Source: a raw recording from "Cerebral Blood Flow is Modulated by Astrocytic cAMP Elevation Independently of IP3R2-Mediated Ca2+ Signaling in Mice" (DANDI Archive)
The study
The authors ask whether a rise in astrocyte cAMP changes brain vessel diameter, and whether that needs calcium release through the IP3 receptor type 2 (IP3R2). bPAC, a bacterial enzyme that makes cAMP under blue light, was expressed in mouse cortical astrocytes by AAV.

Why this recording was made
It is one of many, not chosen for what it shows. The collection images astrocyte cAMP, astrocyte calcium or blood plasma, with IP3R2 knockouts, startle and whisker stimulation as comparisons. Here an awake IP3R2 wild-type male, 20 weeks, with bPAC in astrocytes, gets a 1 s blue-light pulse. One-photon macroscope view of somatosensory cortex from above; vessels are dark, single cells are not resolved. Left: red astrocytic calcium indicator, brighter as calcium rises. Right: smoothed change from the first 14 s (mid-grey none, white +20%, black -20%). Clip 0 to 89.4 s, 0.6 s per frame (three 5 Hz raw frames averaged), an excerpt of a longer recording. Blue light 14.2 to 15.2 s; the even flash then is light leaking into the camera. Motion and bleaching are uncorrected; blood volume and movement also alter brightness. Scale not recorded.

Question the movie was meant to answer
Does the astrocyte calcium signal or the appearance of the vessels change after the blue-light pulse, and if so when, where and in which direction?

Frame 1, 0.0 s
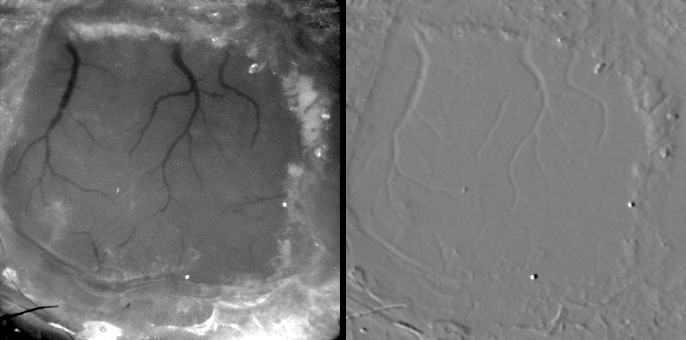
The system is the neurovascular unit of awake somatosensory cortex: pial vessels on the surface, the parenchyma beneath, and astrocytes whose endfeet wrap vessels that penetrate the tissue. The branching trees look dark because blood absorbs light and lacks the indicator, while the grey field between them pools calcium signal from many astrocytes and their processes.

In astrocytes, Gq-coupled receptors, driven for example by noradrenaline during arousal, generate IP3, which opens IP3R2 on the endoplasmic reticulum and releases calcium. Receptors coupled to Gs instead raise cAMP. Here bPAC will make cAMP directly, bypassing receptors, to test whether that alone alters vessel calibre and whether calcium takes part. This mouse has intact IP3R2, so store release remains available.

The cortex is now at rest before the light, and astrocyte calcium sits near its baseline average, as the almost uniform mid-grey parenchyma shows. The main trunks and several branches are slightly paler than their 14 s mean, so they may hold a little less blood or be slightly narrower, as spontaneous vasomotion would produce. However, relief-like edges at the window margin and paired bright-dark spots show that the brain has shifted slightly, which could also outline vessels. This fluctuation is the background against which any response must be judged.

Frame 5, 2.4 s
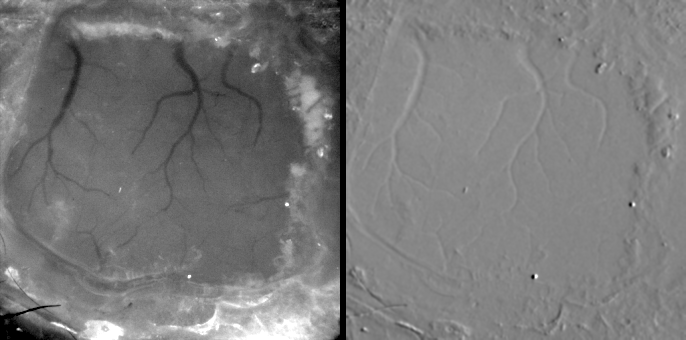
The pial vessels seem to hold less light-absorbing blood while the awake mouse shifts its head, and the astrocytes show no local calcium rise. Vessels, window margin and surrounding bone all move sideways together, and the paired bright-dark spots reverse polarity between 0 and 1.2 s, then hold, so the whole head or its mount has probably moved rather than the brain within the skull.

That displacement explains the paired pale and dark vessel edges, but not all of the pallor. With the vessels aligned, their absorption is about 7% below its pre-light average at 1.2 s and 14% below at 2.4 s, while the main trunks keep their width to within about 1%. The parenchyma brightens by 1 to 2% over the same interval, a little more around the thickest trunk, and the bone brightens too. Less blood in vessels and tissue would fit, as spontaneous vasomotion or a passing fall in blood volume could cause; a change in illumination may add to it but would not by itself reduce vessel contrast.

In other awake mice, locomotion or startle can raise astrocyte calcium seconds later through noradrenaline and IP3. A brightening shared with bone is not that response, and a small postural shift may not recruit it.

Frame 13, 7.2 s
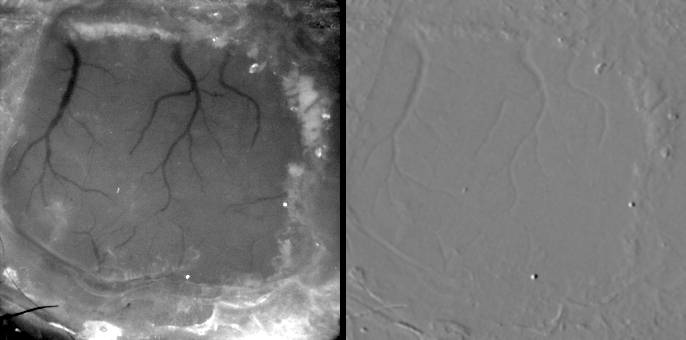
The astrocyte network shows no local calcium signal, and the awake mouse makes a second small head shift. Position holds steady until 4.8 s. By 5.4 s the field has crossed its average position, so the vessel outlines nearly vanish, and by 6.6 to 7.2 s they return with the opposite edges dark. Pial vessels, bone margin and bright spots again move together, so this is displacement of the whole preparation. The trunks stay relatively pale through 6.6 s even when aligned, about 8% below their average absorption, and start to refill by 7.2 s without measurable widening.

The parenchyma does not fade steadily: it dims by 3.6 s, brightens again at 4.8 s and ends near its baseline mean at 7.2 s, evenly and without a focus or wave. Bleaching cannot rise and fall like this, so fluctuating blood volume or illumination is likelier, and the surrounding bone partly follows it.

About 5 s after the first shift, no delayed astrocyte calcium rise has followed. Probably these movements did not release enough noradrenaline to engage IP3-driven release, although arousal itself is not measured here.

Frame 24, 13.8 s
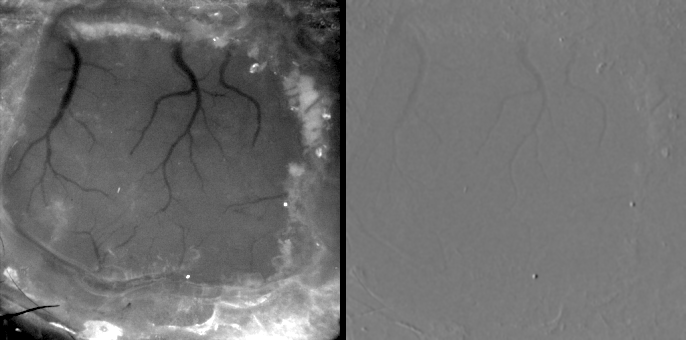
The pial vessels fill spontaneously before any blue light, and the astrocytes enter the pulse without a local calcium signal. Between 6.6 and 7.8 s, with the head nearly still, vessel absorption rises by about 11% and the parenchyma dims by 1 to 2%, as more blood would do to both. The main trunks do not measurably widen. The vessels then fluctuate near that level and darken slightly again at 13.2 to 13.8 s along trunks and several branches.

The head drifts back toward its average position between 8.4 and 11.4 s, so the paired bright and dark vessel edges fade and the late darkening is little affected by displacement. Spontaneous vasomotion is a sufficient cause, although a focus change cannot be fully excluded.

The parenchyma dims evenly at 13.2 to 13.8 s, by about 1%, and the surrounding bone dims nearly as much, so illumination probably contributes beside blood volume. No calcium wave or focus appears. Any vessel darkening after the pulse must exceed this baseline change, or last clearly longer, before it can be credited to bPAC.

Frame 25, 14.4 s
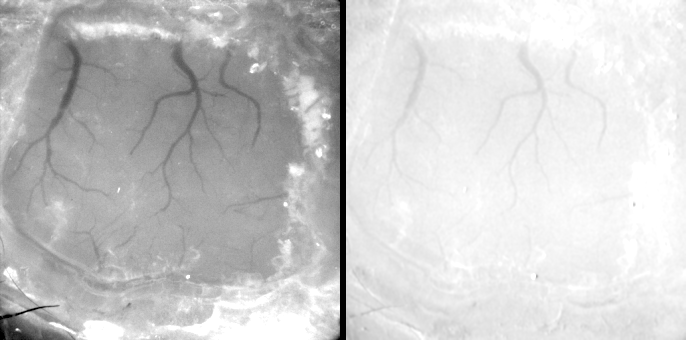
Blue light is now reaching the astrocytes and should be switching on bPAC: its flavin-binding domain absorbs the light and the enzyme starts turning ATP into cAMP. In other work bPAC stays active for several seconds or more after light ends, so cAMP probably builds beyond this 1 s pulse. cAMP itself is not measured here.

Neither calcium nor calibre can be read yet. Parenchyma, bone and window margin all brighten within one frame, as leaked light would make them; a calcium rise would not include the bone. The pial vessels gain proportionally less, so they stand out as darker lines. A uniform added glow would do the opposite, so part of the extra light probably comes from the tissue, by reflection or fluorescence, with haemoglobin absorbing it over vessels. That contrast is therefore not evidence of dilation, and the trunks show no clear widening.

Later changes could also include the mouse's reaction to the flash or a direct effect of light on vessels.

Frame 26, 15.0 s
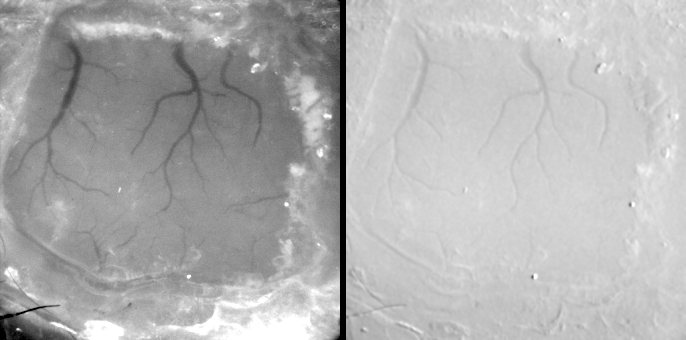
The astrocytes have now received most or all of the 1 s pulse, and their bPAC should keep making cAMP for a while, but neither calcium nor vessel calibre shows a response that can be separated from the light. The glow falls sharply within one frame over cortex, bone and window margin together. The light ends during this averaged frame, so the remaining even brightness is probably leaked light, not a calcium rise; its patches are brightest over the margin tissue, and no wave or focus appears in the parenchyma.

The mouse has also shifted its head slightly: bright spots at the window edge reverse their light and dark sides, and the vessels regain two-sided relief. This could be a reaction to the flash, but similar shifts occurred unprompted earlier. If the flash did arouse the animal, noradrenaline could later raise astrocyte calcium independently of bPAC. The trunks still look faintly dark, as before the pulse, without clear widening.

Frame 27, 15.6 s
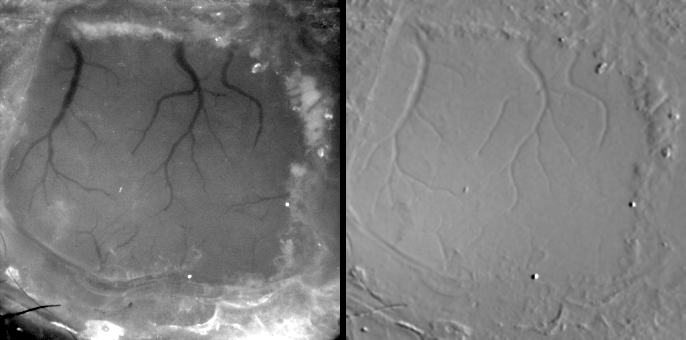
The astrocyte calcium signal is probably rising just after the pulse, in one part of the cortex. The leaked light has gone, since bone is back near its baseline, yet the parenchyma is 1 to 2% above its baseline mean and 3 to 4% above around the fine branches of the thickest pial trunk. A similar head displacement before the light gave no such regional brightening, so movement does not explain it.

Calcium release in astrocytes is one explanation, either downstream of bPAC-made cAMP or through noradrenaline after the flash. Direct photoactivation of the red indicator is another: R-GECO1, a related sensor, brightens after blue light and recovers with a half-life below 1 s (PMC3586699). How the signal evolves over the next seconds should help separate them. Astrocyte cAMP is probably near its peak, as bPAC's effect in neurons peaked about 1.2 s after a brief flash (PMC8522238).

The mouse's head shift has grown, and bright spots at the window edge and the trunks show strong two-sided relief, pale on one flank and dark on the other. With the vessels aligned, the faint overall darkness seen just before the pulse has not persisted, so there is no early dilation. A reaction to the flash is plausible but unproven.

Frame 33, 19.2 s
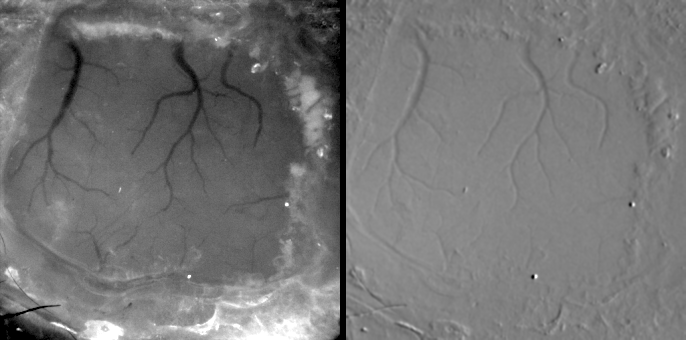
The cortex shows a clear local response: the astrocyte calcium signal continues to rise after the light ends, then partly falls. Around the fine branches of the thickest pial trunk the parenchyma reaches about 5% above baseline at 16.2 to 16.8 s, holds near that level at 17.4 s, and declines to about 1.5% by 19.2 s. Distant parenchyma gains only about 2% and nearby bone little, while a small patch within the responding area rises less.

The signal grows after the light, so lingering photoactivation of the indicator could contribute but hardly explains all of it. The link to the light is strong, because another pulse in this mouse and pulses in other animals brightened a similar region at the same time. One was an IP3R2 knockout, so the early rise need not require IP3R2 calcium release. The signal may still mix calcium, indicator photophysics and arousal.

From 17.4 to 19.2 s the pial vessels darken along trunks and branches while the head holds still. Their absorption rises about 11%, to roughly 9% above its pre-light average, as the parenchyma dims. They probably take on more blood or dilate slightly, although trunk width changes by only about 1% in this interval. A spontaneous filling of equal size preceded the light, and blue light alone can dilate arterioles in naive mice (PMC5290324), so a bPAC cause is not established.

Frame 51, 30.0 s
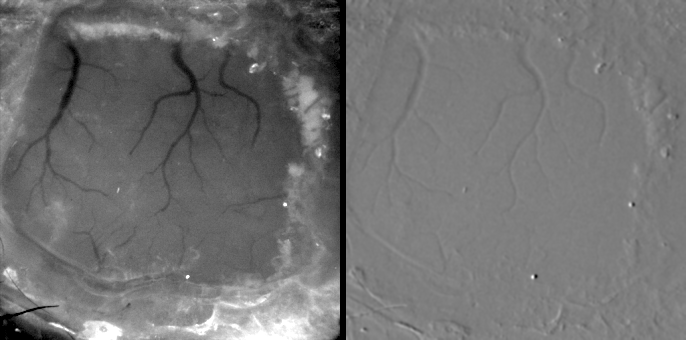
The local astrocyte calcium signal has a weak tail lasting well beyond the pulse, and the pial vessels stay slightly darker for much of it. Around the fine branches of the thickest trunk the parenchyma fluctuates between about 1 and 2.7% above baseline from 19.8 to 28.2 s, roughly 1.4% brighter than distant parenchyma, and this regional excess shrinks to about half by 30.0 s. It survives the head's return to its average position, so displacement does not create it. In other cells bPAC's effect declined with a half-time near 10 s after a brief flash (PMC8522238), so slow calcium signalling downstream of cAMP would fit; a lasting arousal response or uneven blood volume could also contribute.

Vessel absorption stays about 2 to 7% above its pre-light average through 26.4 s, then drops to about 4% below at 27.6 to 28.2 s and recovers by 30.0 s. The thickest trunk is about 3% wider than its pre-light average until 25.8 s, a change close to the limit of resolution. That extra width ends abruptly when the head shifts by 26.4 s, so position or focus may contribute, but the earlier displacement in the same direction brought no such widening.

The mouse holds its shifted posture through 25.8 s, lies near its average position at 26.4 to 28.8 s, then shifts the opposite way by 30.0 s. A modest, transient filling or dilation is therefore likely, its cause unsettled.

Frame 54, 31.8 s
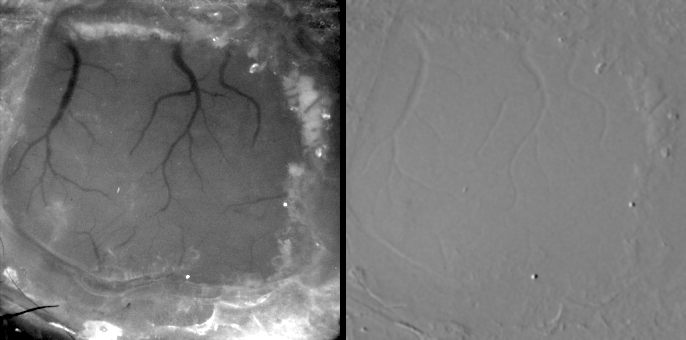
The pial vessels lose a little blood or narrow slightly, and the astrocyte signal shows no new local rise. Between 30.0 and 31.8 s vessel absorption falls by about 7%, the dark flanks of several pial branches soften, and the parenchyma brightens gradually by about 1%. The mouse keeps its new head position from 30.6 s, with bright spots holding the same polarity, so displacement does not explain the change, although no trunk clearly narrows.

Less blood absorbing light would brighten vessels and tissue together. The brightening is slightly larger around the fine branches of the thickest trunk, where the weak regional excess left after the pulse is still about 0.9%, but most of it is shared by distant parenchyma and partly by bone. It has no focus or travelling front. Bleaching cannot reverse like this, so fluctuating blood volume or illumination must also have contributed to the dimness at 30.0 s.

About 17 s after the pulse began, this resembles spontaneous fluctuation more than a delayed bPAC response.

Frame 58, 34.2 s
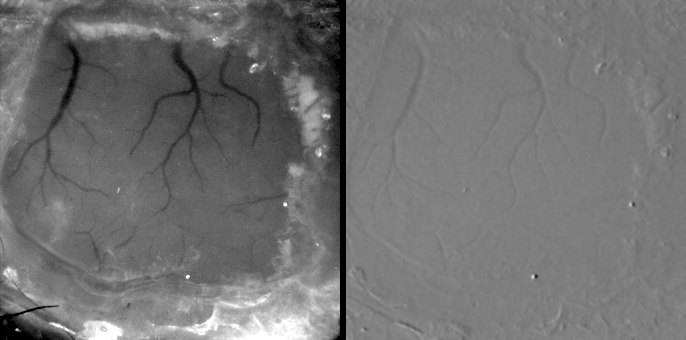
The pial vessels probably fill slightly or dilate a little. Between 31.8 and 34.2 s their dark flanks strengthen gradually along the trunks, and thin branches stand out as dark lines, while pale flanks persist on some. The mouse holds its head nearly still, with bright spots keeping their polarity, so a large shift does not explain this, although a residual subpixel shift or focus change might. No wall visibly moves outward.

The parenchyma dims weakly and evenly, reversing the brightening at 31.8 s, without a focus or wave. More blood absorbing light could darken both vessels and tissue; a small fall in astrocyte calcium is possible, but nothing separates it from absorption or illumination, as the surroundings dim slightly too.

bPAC-made cAMP acting slowly on vessels could contribute about 20 s after the pulse began. However, the vessel darkening is no clearer than that at 13.8 s before the light, so spontaneous vasomotion remains sufficient unless it grows or persists.

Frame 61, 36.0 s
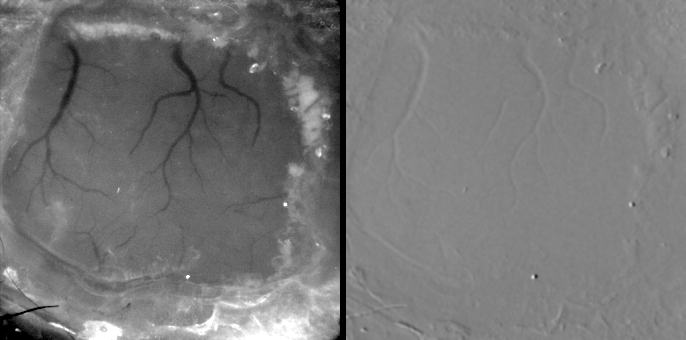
The pial vessels lose the slight extra darkness they had at 34.2 s, so the possible filling or dilation has not grown or persisted. From 34.8 to 36.0 s the dark flanks of the trunks soften and the pale flanks become more obvious, while several thin branches that stood out as dark lines fade. The mouse keeps its head in the same shifted position, as the unchanged polarity of the bright spots shows. A little less blood in the vessels would fit, but a residual subpixel shift would too, and no wall visibly moves inward.

The parenchyma brightens weakly and evenly over the same interval, and the surroundings do so as well. Falling blood absorption or illumination therefore explains it at least as well as an astrocyte calcium rise; no focus or wave appears.

Vessels and tissue have gone paler, darker and paler again within about 4 s. That reversibility, about 21 s after the pulse began, favours spontaneous fluctuation or movement over a building bPAC effect.

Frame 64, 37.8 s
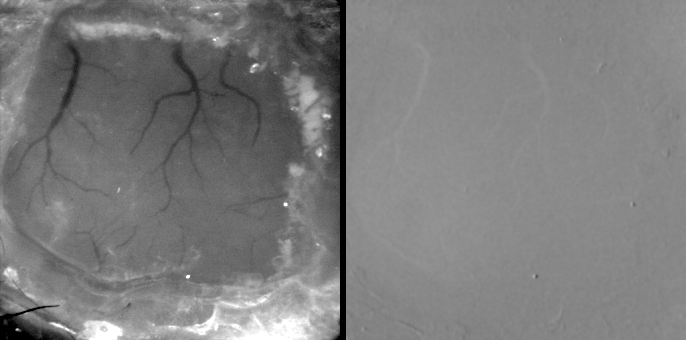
The pial vessels hold less blood or narrow very slightly about 23 s after the pulse began, and the cortex around them brightens as a whole. Vessel absorption falls to about 11% below its pre-light average by 37.8 s, and the main trunks look faintly pale across much of their width. The trunks' width does not change measurably, so the pallor may reflect blood content more than calibre.

The parenchyma brightens slightly by 37.2 s and more by 37.8 s, by about 1.5% over the interval. This added brightness is even: distant parenchyma and the surrounding bone gain as much as the area that responded after the pulse, which merely remains slightly brighter than the rest. An astrocyte calcium rise would not include bone, so less blood together with a change in illumination explains it better.

The mouse moves its head back closer to its average position between 37.2 and 37.8 s, and the two-sided vessel relief largely disappears. The pallor began while the head was nearly still, so displacement is not its main cause. If the movement reflects arousal, noradrenaline could drive IP3R2 release in the coming seconds, but no local rise is visible yet.

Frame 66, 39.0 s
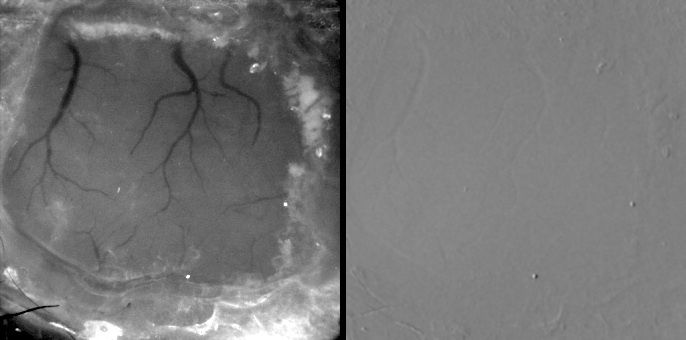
The cortex loses the brightness it gained at 37.8 s, and no astrocyte calcium rise follows the head movement. The parenchyma dims by 38.4 s and is within 0.4% of its baseline mean at 39.0 s. Distant parenchyma and the surrounding bone dim as much as the area that had responded after the pulse, so a whole-field change in blood volume or illumination explains the episode better than calcium. In other awake mice, noradrenaline-driven IP3R2 release usually lasts several seconds or more.

The pial vessels refill partly: their absorption recovers from about 11% to 5% below its pre-light average. The mouse makes a small head shift at 38.4 s that restores two-sided vessel relief, then by 39.0 s the relief softens, leaving a faint dark flank beside a pale one. No wall visibly moves.

This episode differs from the brightening just after the pulse, which was concentrated around the fine branches of the thickest trunk, left bone almost unchanged and had a long tail. It therefore does not count against that earlier rise being a response to the light.

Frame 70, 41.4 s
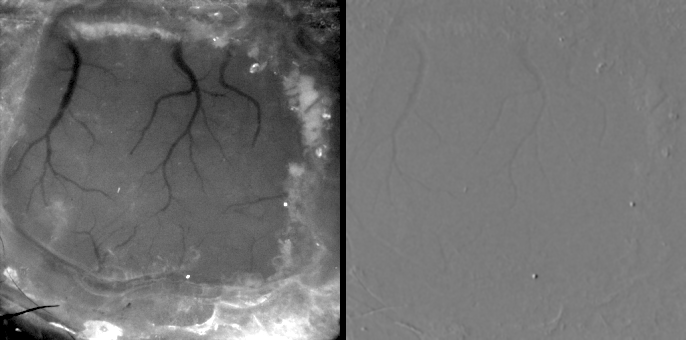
The pial vessels probably take on a little more blood or dilate slightly, about 27 s after the pulse began. At 40.2 s the trunks are still faintly pale, by 40.8 s dark flanks appear, and by 41.4 s the trunks and many thin branches are dark along their length. The mouse holds its head nearly still, as the unchanged polarity of the bright spots shows. Displacement would pair dark flanks with pale ones, so it explains this poorly, although a small focus change could sharpen the vessels. No wall visibly moves outward.

The parenchyma dims weakly and evenly, without a focus or wave. More absorption by blood fits, but the surroundings also dim slightly, so a fall in illumination may contribute and an astrocyte calcium decrease cannot be inferred.

The change spreads across branches more evenly than at 34.2 s, but it is small and clear in only one frame. Spontaneous vasomotion remains sufficient; a slow bPAC effect would need it to persist or grow.

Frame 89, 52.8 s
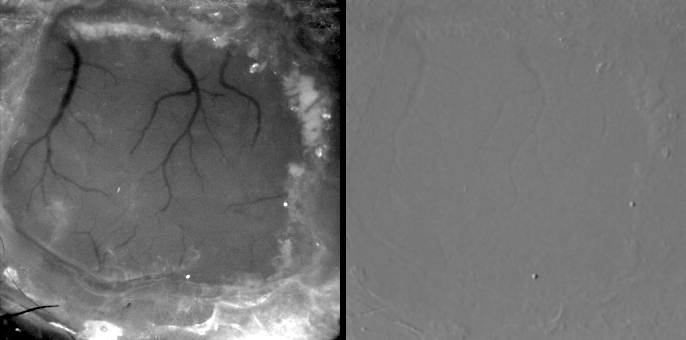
The pial vessels repeatedly fill slightly and recover between about 28 and 39 s after the pulse began. Their darkness strengthens through 43.2 s across trunks and thin branches, largely fades by 45.0 s, returns weakly at 47.4 s and more clearly at 51.0 s, then fades again by 52.2 to 52.8 s. Each time absorption swings by roughly 5 to 11%, while the two main trunks keep their width to within a few percent, so more blood is better supported than dilation. The bright spots keep their polarity throughout and the head is nearly still, so displacement cannot produce these swings.

The peaks come about 4 s apart, faster than the roughly 0.1 Hz vasomotion described in other work (PMC11023696), and three of them do not establish a rhythm. The absorption is no higher than at 13.2 s before the light, so spontaneous fluctuation remains sufficient.

The astrocytes show no calcium wave or focus, and the weak regional excess left after the pulse has faded to almost nothing by 50 to 53 s. The parenchyma dips with the vessel darkening, as more blood would cause, and is slightly dimmer overall by 51.0 to 52.8 s along with the surroundings, so bleaching or illumination may also contribute.

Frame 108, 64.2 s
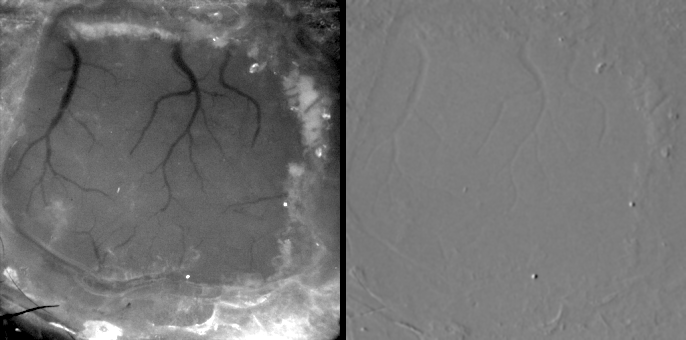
The cortex keeps no clear response by 50 s after the pulse began: the regional astrocyte brightness has gone, and the pial vessels go on fluctuating around their baseline. At 54.6 to 55.8 s the trunks turn faintly pale, their absorption about 7 to 10% below its pre-light average, so the darkening of the previous 12 s has gone.

The mouse then shifts its head slightly. By 56.4 s the vessels and bone margin gain paired pale and dark edges together, which soften gradually through 64.2 s. Beneath this relief the vessels refill: with displacement removed, absorption reaches about 2% above average at 58.8 s, dips by 61.2 s and is back at 63.0 s. No trunk measurably changes width with these swings.

The parenchyma is dimmest at 58.8 s, when the vessels are darkest, and slightly brighter through much of 60.0 to 64.2 s, evenly and along with the surroundings. Blood absorption therefore explains it better than calcium, with some change in illumination. The refilling comes about 8 s after that at 51.0 s, but the peaks around it are only 4 s apart, so vessel filling is irregular rather than paced by one clear rhythm.

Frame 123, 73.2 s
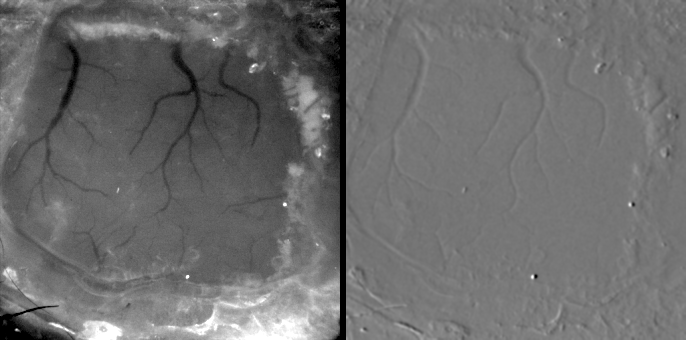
The cortex still shows no lasting change in astrocyte calcium or vessel calibre by 59 s after the pulse began, but the pial vessels briefly turn pale as the head moves again. Up to 69.6 s the mouse stays nearly still, and the faint darkening of some trunks at 66.0 and 68.4 s does not build, so it resembles the earlier fluctuations.

Between 69.6 and 70.2 s the pale and dark vessel edges strengthen together with those of the window margin and surrounding bone, while the bright spots keep their polarity, so the whole preparation has moved further in the direction it was already displaced. The vessels look mostly pale at 70.2 to 72.0 s. Displacement explains the relief, but even when aligned the vessels absorb about 6 to 10% less than their average, then return to it by 73.2 s with the head held still. The parenchyma brightens and dims with them, so blood content probably falls and recovers; no trunk clearly narrows.

The astrocytes show no wave or focus after the movement, so it probably did not trigger detectable IP3R2-driven release within these 3 s; a slower arousal response remains possible.

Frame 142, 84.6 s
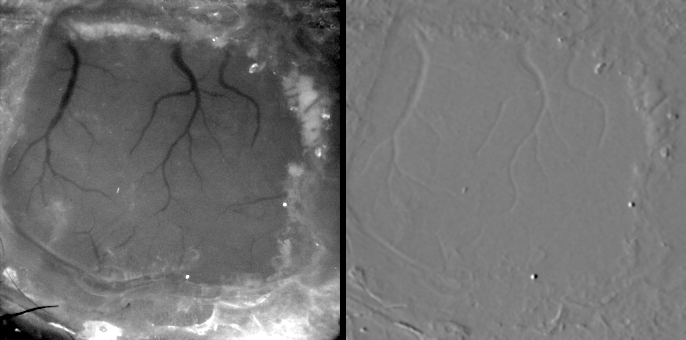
The pial vessels briefly lose blood or absorption and refill about 63 to 65 s after the pulse began, while the astrocytes stay without a local calcium signal. Vessel absorption falls from about its average at 75.0 to 75.6 s to 13% below it at 77.4 to 78.0 s, when trunks and branches look paler, and returns by 79.2 s. The mouse holds its head nearly still, and trunk width stays within about 1 to 2% of its values before and after, so displacement does not explain this and clear constriction is not shown. A smaller pallor begins by 84.0 to 84.6 s.

The parenchyma brightens by about 1% at 78.0 s and again slightly at 84.6 s, evenly and with the surrounding bone, as less blood, perhaps with a change in illumination, would cause. No wave or focus appears, so the slower arousal response left open after the head shift near 70 s is not seen within about 15 s.

The size of the dip resembles the pallor at 2.4 s, before the light, so spontaneous fluctuation is sufficient and a late bPAC constriction is not supported.

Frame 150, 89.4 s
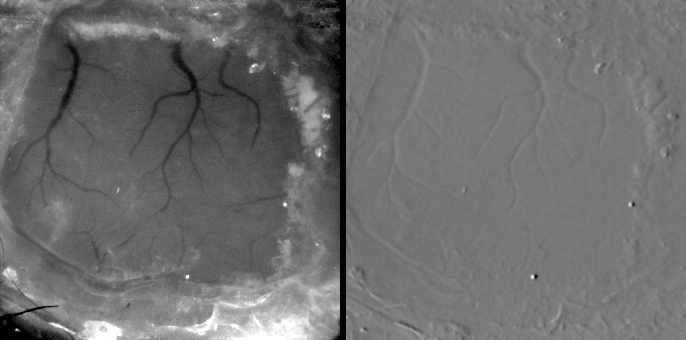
The cortex stays near its resting state to the end of the clip, about 75 s after the pulse began. The parenchyma dims by about 1% at 88.8 to 89.4 s, evenly and with the surrounding bone, so illumination or blood absorption explains it better than falling astrocyte calcium. The pial vessels fluctuate by a few percent around their average absorption, darker at 85.8 and 88.2 to 88.8 s, while the mouse holds its displaced head position, and no wall clearly moves.

Across this trial the astrocyte signal did respond after the light: a local rise beginning by 15.6 s, strongest at 16.2 to 16.8 s, with a weak tail until roughly 40 s, but no travelling wave. Its timing ties it to the pulse; how much is calcium, and whether cAMP or arousal drives it, is not shown.

The vessels show no lasting change. Their greatest absorption outside the flash came at 19.2 s and stayed slightly raised to about 26 s, which would suit a transient effect as phosphodiesterases break down cAMP. However, swings of equal size occurred before the light, and one trial cannot separate a bPAC effect from spontaneous filling.

